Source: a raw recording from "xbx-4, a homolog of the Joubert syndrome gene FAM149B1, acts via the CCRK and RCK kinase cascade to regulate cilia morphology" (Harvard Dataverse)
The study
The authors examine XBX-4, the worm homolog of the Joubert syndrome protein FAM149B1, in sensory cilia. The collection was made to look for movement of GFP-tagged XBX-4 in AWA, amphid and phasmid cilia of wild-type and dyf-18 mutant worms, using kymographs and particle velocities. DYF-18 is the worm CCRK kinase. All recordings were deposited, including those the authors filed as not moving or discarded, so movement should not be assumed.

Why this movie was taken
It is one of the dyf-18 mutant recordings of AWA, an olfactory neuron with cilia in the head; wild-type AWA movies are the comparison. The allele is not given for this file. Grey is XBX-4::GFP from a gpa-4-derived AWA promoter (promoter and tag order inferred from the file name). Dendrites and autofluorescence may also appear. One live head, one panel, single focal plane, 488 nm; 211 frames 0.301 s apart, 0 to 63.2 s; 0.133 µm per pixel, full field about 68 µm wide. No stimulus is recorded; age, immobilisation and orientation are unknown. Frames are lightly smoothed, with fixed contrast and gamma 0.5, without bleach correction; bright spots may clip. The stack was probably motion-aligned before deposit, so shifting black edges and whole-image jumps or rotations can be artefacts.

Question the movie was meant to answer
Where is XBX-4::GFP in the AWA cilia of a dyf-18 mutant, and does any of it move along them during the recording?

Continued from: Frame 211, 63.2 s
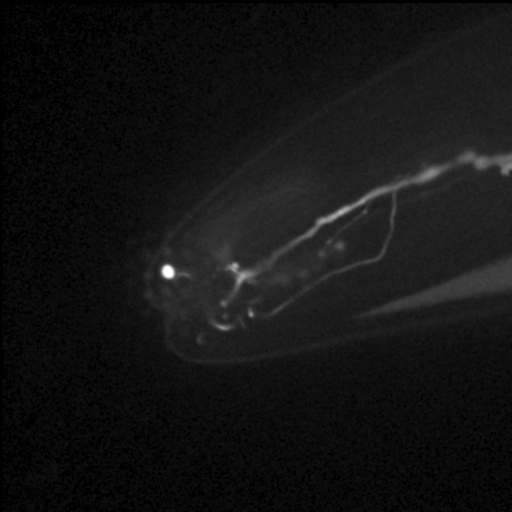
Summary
XBX-4::GFP labels what is probably the AWA dendrite and the ciliary region at its end. There, in worm cilia generally, kinesin-2 and dynein motors move IFT trains that DYF-18 helps regulate; in AWA, movement of an IFT protein has been seen mainly in the primary ciliary stalk and very rarely in the thin branches [PMC11593760]. At 0.0 s the protein fills the dendrite and is concentrated at a forked junction, probably the ciliary base. It extends along a branch of about 4.6 µm ending in a spot beside a curved filament, and another intense spot lies at the nose tip.

This arrangement persists to 63.2 s. In the longest intervals (0–8.1, 29.5–37.6, 37.6–45.7 and 45.7–53.6 s), the branch spot stays within about 0.1 µm of its place relative to the junction, although a typical train would cover 4–8 µm. Brightness is less steady: near 40.0 s and at 51.2 s the junction, branch and nearby puncta dim together within 0.6 s or less, a smaller shared dip comes near 13 s, and the junction brightens by about a third around 22–24 s. Such shared or opposite changes without displacement are best read as focus. Around 15 s, 21–25.6 s and 54–63 s the front of the head shifts and carries all the processes with it, by probable muscle-driven flexing mixed with realignment. XBX-4 is therefore probably mostly anchored, stalled or exchanging without net change.

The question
The movie answers partly. In this dyf-18 mutant, XBX-4::GFP lies in the dendrite, the putative ciliary base and at least the proximal ciliary branch (0.0 s, same positions at 45.7 and 63.2 s), so its entry does not appear to need DYF-18. That would fit genetic work placing XBX-4 as a regulator of DYF-18 [PMC9391949]. No movement along the branch is resolved; a regular stream of trains at about 0.7 µm/s and brighter than roughly 5% of the branch should have been detectable there. Dimmer or rare trains, balanced diffusion and movement outside the focal plane remain possible, and faint movement along the thin side process is less well excluded. The shifts at 21.4 and 24.7 s are shared by tissue or image and are not transport.

The stillness should not be generalised. In two other dyf-18 recordings XBX-4::GFP signal does travel: outward along a looping process from the bright ending in one, and rearward along the dendrite and its companion process in the other, at roughly 0.3 to 1 µm/s. Loss of DYF-18 therefore does not abolish all XBX-4 movement. The ciliary boundary is unmarked, and a quantified wild-type comparison is still needed.

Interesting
1. A thin process almost 30 µm long meets the dendrite well behind the junction and runs to the ciliary region, clearest at about 52 s; a finer beaded process runs between it and the dendrite. Another dyf-18 recording shows a similar long companion process, while two wild-type recordings show none this long in their plane. AWA grows ectopic branches from the region at the ciliary base when IFT is lost [PMC11593760], but these processes meet the dendrite farther back. That they are real is fairly certain; whether they are AWA branches or another neuron is not. Z-stacks with a second AWA marker, in several mutant and wild-type worms, would test this.

2. The curved filament and the short curved segment in the lower nose (63.2 s) could be curled or over-long cilia, or normal AWA branches cut by the focal plane. Loss of DYF-18 is reported to elongate cilia [PMC9391949], and another dyf-18 recording shows a long looping process, so abnormal shape is plausible; confidence here is low to moderate. A membrane or tubulin marker in three dimensions, with DYF-18 rescue, would test it.

3. The nose-tip spot stays intense and swings with its attached filament at 25.6 s, suggesting XBX-4 accumulated at a process end. An end-on process or autofluorescence could also contribute, and no such spot stands out in the other recordings examined. Confidence is moderate that it belongs to a process, low that XBX-4 accumulates there. Unlabelled controls, unclipped imaging and FRAP would test its origin and turnover.

